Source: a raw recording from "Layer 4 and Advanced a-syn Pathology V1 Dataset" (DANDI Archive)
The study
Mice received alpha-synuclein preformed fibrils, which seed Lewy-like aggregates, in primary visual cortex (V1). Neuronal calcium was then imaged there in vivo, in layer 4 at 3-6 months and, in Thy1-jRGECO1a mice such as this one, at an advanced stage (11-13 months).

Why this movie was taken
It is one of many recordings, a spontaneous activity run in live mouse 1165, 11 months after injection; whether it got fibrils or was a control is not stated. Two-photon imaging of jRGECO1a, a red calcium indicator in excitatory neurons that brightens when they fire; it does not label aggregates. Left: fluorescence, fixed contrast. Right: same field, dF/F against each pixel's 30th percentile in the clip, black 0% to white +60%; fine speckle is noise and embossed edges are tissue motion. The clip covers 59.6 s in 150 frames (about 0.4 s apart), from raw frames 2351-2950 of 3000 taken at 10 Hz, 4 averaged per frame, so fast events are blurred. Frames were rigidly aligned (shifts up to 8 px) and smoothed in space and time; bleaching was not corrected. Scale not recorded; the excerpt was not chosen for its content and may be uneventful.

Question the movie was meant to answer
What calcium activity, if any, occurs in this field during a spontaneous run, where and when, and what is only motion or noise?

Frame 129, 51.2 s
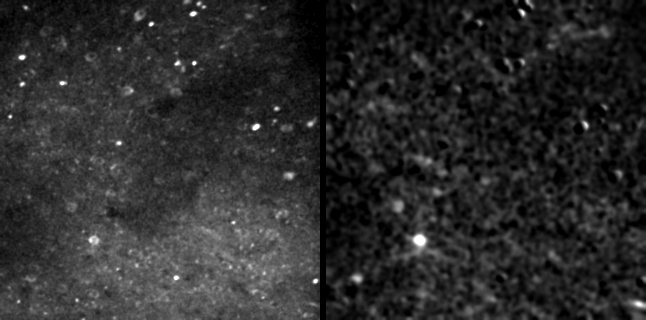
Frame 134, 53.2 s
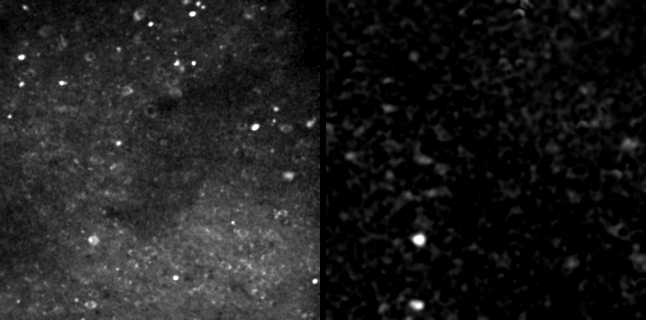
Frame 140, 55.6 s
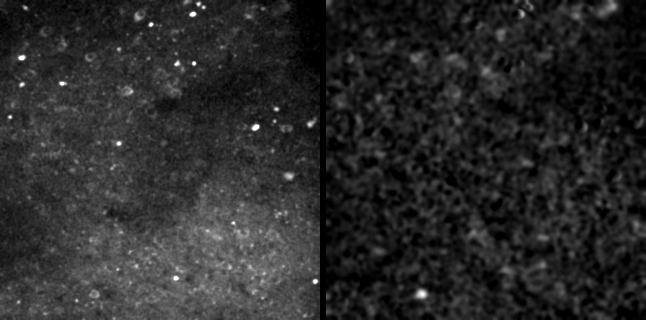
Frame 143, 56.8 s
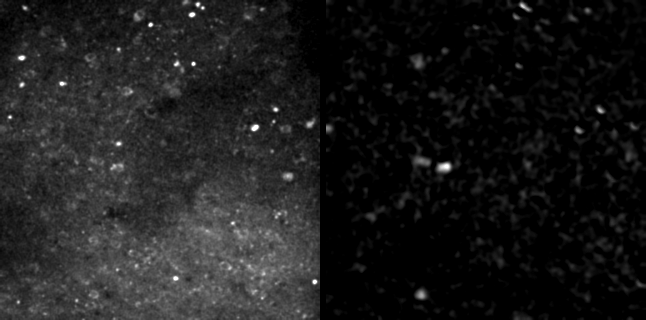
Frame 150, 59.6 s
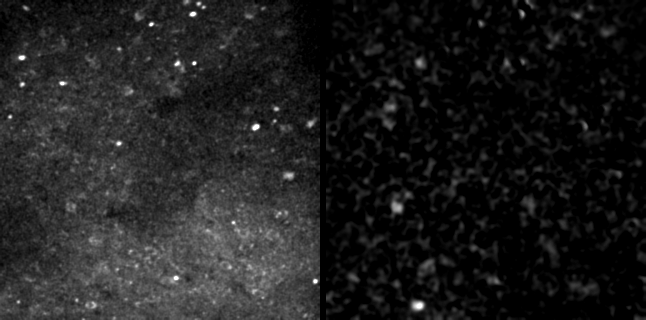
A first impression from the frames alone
Two touching neurons take turns four times running, about 2.5-3 s apart. Frames: the upper ring is bright near 50.4 s, the lower near 52.8 s, the upper near 55.6 s, and the lower from 58.4 s to the end. A similar handover (lower 15.6, upper 16.8 s) occurs earlier. Each outline keeps its own place and each cell is near baseline at the other's peak, although they should share local input. Knowledge: excitatory neurons can suppress neighbours through shared interneurons, and both cells may also be paced by the 2-4 s population rhythm. Inference: real alternation could reflect disynaptic inhibition or opposite input preference. Chance in two sparse cells, or tilting tissue exposing one ring at a time, is not excluded.

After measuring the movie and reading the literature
Two touching neurons fire separately; turn-taking fits chance
Two touching brain cells do light up in turn four times at the end of this clip, but over the whole minute one fires often and the other only three times, and turn-taking this orderly is what chance would give.

First, what could not be tested: the full 3000 frames at 10 Hz were not available, no structural channel exists, and the pair could not be found in other clips of this mouse. Cause and mechanism are therefore untested.

Two ring-shaped neurons touch near the lower edge of the field. In the last ten seconds they brighten in turn: upper 50.4 s, lower 52.8 s, upper 55.6 s, lower 58.8 s. Lower is still bright when the clip ends. Each outline stays in place, and at 3 of 3 lower peaks upper is at baseline, with or without neuropil correction. The first reader described the pixels correctly.

Tissue movement is a poor explanation: structure around the pair is as alike between upper-peak and lower-peak frames as between random frames (r=0.945, p=0.34), although a small vertical shift correlates -0.28 with upper. Averaging and smoothing would create false overlap rather than false alternation (inference).

The whole minute changes the meaning. Upper has 6-11 events, depending on threshold; lower has three. Most upper events follow another upper event. With all three lower events counted, switches, run length and minimum gap match random or shifted placement (p=0.23-0.78). Overlap is not below chance (p=0.34-0.40). Alternating runs of at least four occur in 172 of 1431 cell pairs in this movie, against 152 after shifting.

Some measurements point the other way. The ending gives r=-0.55, the lowest of 22 cells, with p=0.08 or 0.01 by null. One of three whole-clip statistics gives p=0.022. These are uncorrected, and the window was chosen because it alternates; about 26% of 244 far-apart pairs have some 12-second window as negative.

Inhibition between neighbours is a real cortical mechanism (abstracts), but nothing here demonstrates it. The gaps are 1.2-3.2 s and upper is not driven below its usual quiet level. Among 18 touching pairs in three movies, 12 overlap more than shifted traces. Two, both in 16238511, overlap significantly less (p<=0.01); they were not followed up. Lower shares two of its three events with a cell 65 px away (r=0.64) that upper ignores, which hints at different inputs.

Whether this animal received fibrils is unknown, so nothing follows about pathology. No source paper was found. The nearest paper opened reports cat V1 pairs averaging 0.03 with a weak negative tail, so an uncorrelated pair is ordinary and nothing is left as new. I infer two independently active cells. The deciding test is to count joint events against shuffles in the full recording.

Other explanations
1. The cells belong to different co-active groups (different inputs) without inhibiting each other: about 14%. For: lower follows a ring 65 px away at (92,240) (r=0.64), upper does not (r=-0.08). Against: only 2 of 3 lower events are shared (15.6 and 52.8 s); the far ring shows only a small rise, about 10%, at 58.8 s. Compatible with chance timing.
2. Disynaptic inhibition between neighbours: about 4%. For: known slice circuitry (abstracts); 2 of 18 touching pairs, both in 16238511, overlap less than chance at p<=0.01. Against: gaps of 1.2-3.2 s far exceed disynaptic inhibition (established knowledge); upper stays at an ordinary quiet level at lower peaks (15th-29th percentile of its trace); 12 of 18 touching pairs overlap more than the shift mean (mean z=+1.41; +1.01 +/- 0.39 without the top pair), though optical bleed could raise this. Suppression of a silent cell is invisible in this indicator. No causal test is possible.
3. Tissue tilt or depth change: about 1%. Against: surrounding structure is as alike between upper-peak and lower-peak frames as between random frames (r=0.945, p=0.34); similarity to the mean correlates 0.02 and 0.08 with the cells. For: small vertical shift correlates -0.28 with upper, and one punctum's y 0.31. No structural channel exists to finish this test.
4. Population pacing: about 1%. Global-signal correlation with either cell is at most 0.29 within +/-2 s.
5. Neuropil-subtraction artefact: excluded, same pattern without subtraction.
6. Processing or excerpting: 4-frame averaging and 1-2-1 smoothing blur events over about 1 s, which would add false overlap and not false alternation (inference), but they hide sub-second order. Excerpting matters: the run stops only because the clip does, and the run was picked from 60 s of a 300 s recording.

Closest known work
PMC4725109, opened by passage, the nearest: cat V1 electrodes, 22,705 pairs, mean correlation 0.03 with a weak negative tail, falling with distance. Same: a near-zero pair is ordinary. Differs: species, method, anaesthesia, spacing of at least 400 um.
PMC8643497, opened by passage: two-photon imaging 9 months after striatal fibril injection; all-pairs correlations against circular shuffles; no group difference at rest, higher correlation during whisking. Same approach and disease model; differs in area (S1), and the passages read report no alternating neighbours.
PMC7604497, opened by passage: theory of single-neuron perturbations in mouse V1, citing feature-specific suppression between excitatory neurons. Same idea as the inhibition reading, but causal. The cited experiment PMC6682407 could not be opened.
PMC2935452, PMC6173769, not opened (abstracts): lateral inhibition through Martinotti cells.
PMC6181368, opened by passage: Thy1-jRGECO1a with a nuclear export signal and lysosomal accumulation, which fits rings and static puncta; half-decay 0.11-0.18 s.
What is left as new: nothing established.

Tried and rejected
Matching the field to the other two clips of mouse 1165 failed. A first all-pairs analysis used a 12-22 px annulus that included neighbours and probably biased correlations down at 14-20 px; it was repeated with cells masked out. The 16238564 touching pair with a run of 5 is positively correlated overall (r=0.31), so a run count alone does not show alternation. The main pair at (237,29)/(229,36), r=0.81, may be one cell or shared motion, so the pooled mean is also given without it. The full 10 Hz recording was not available, so that test could not be run.

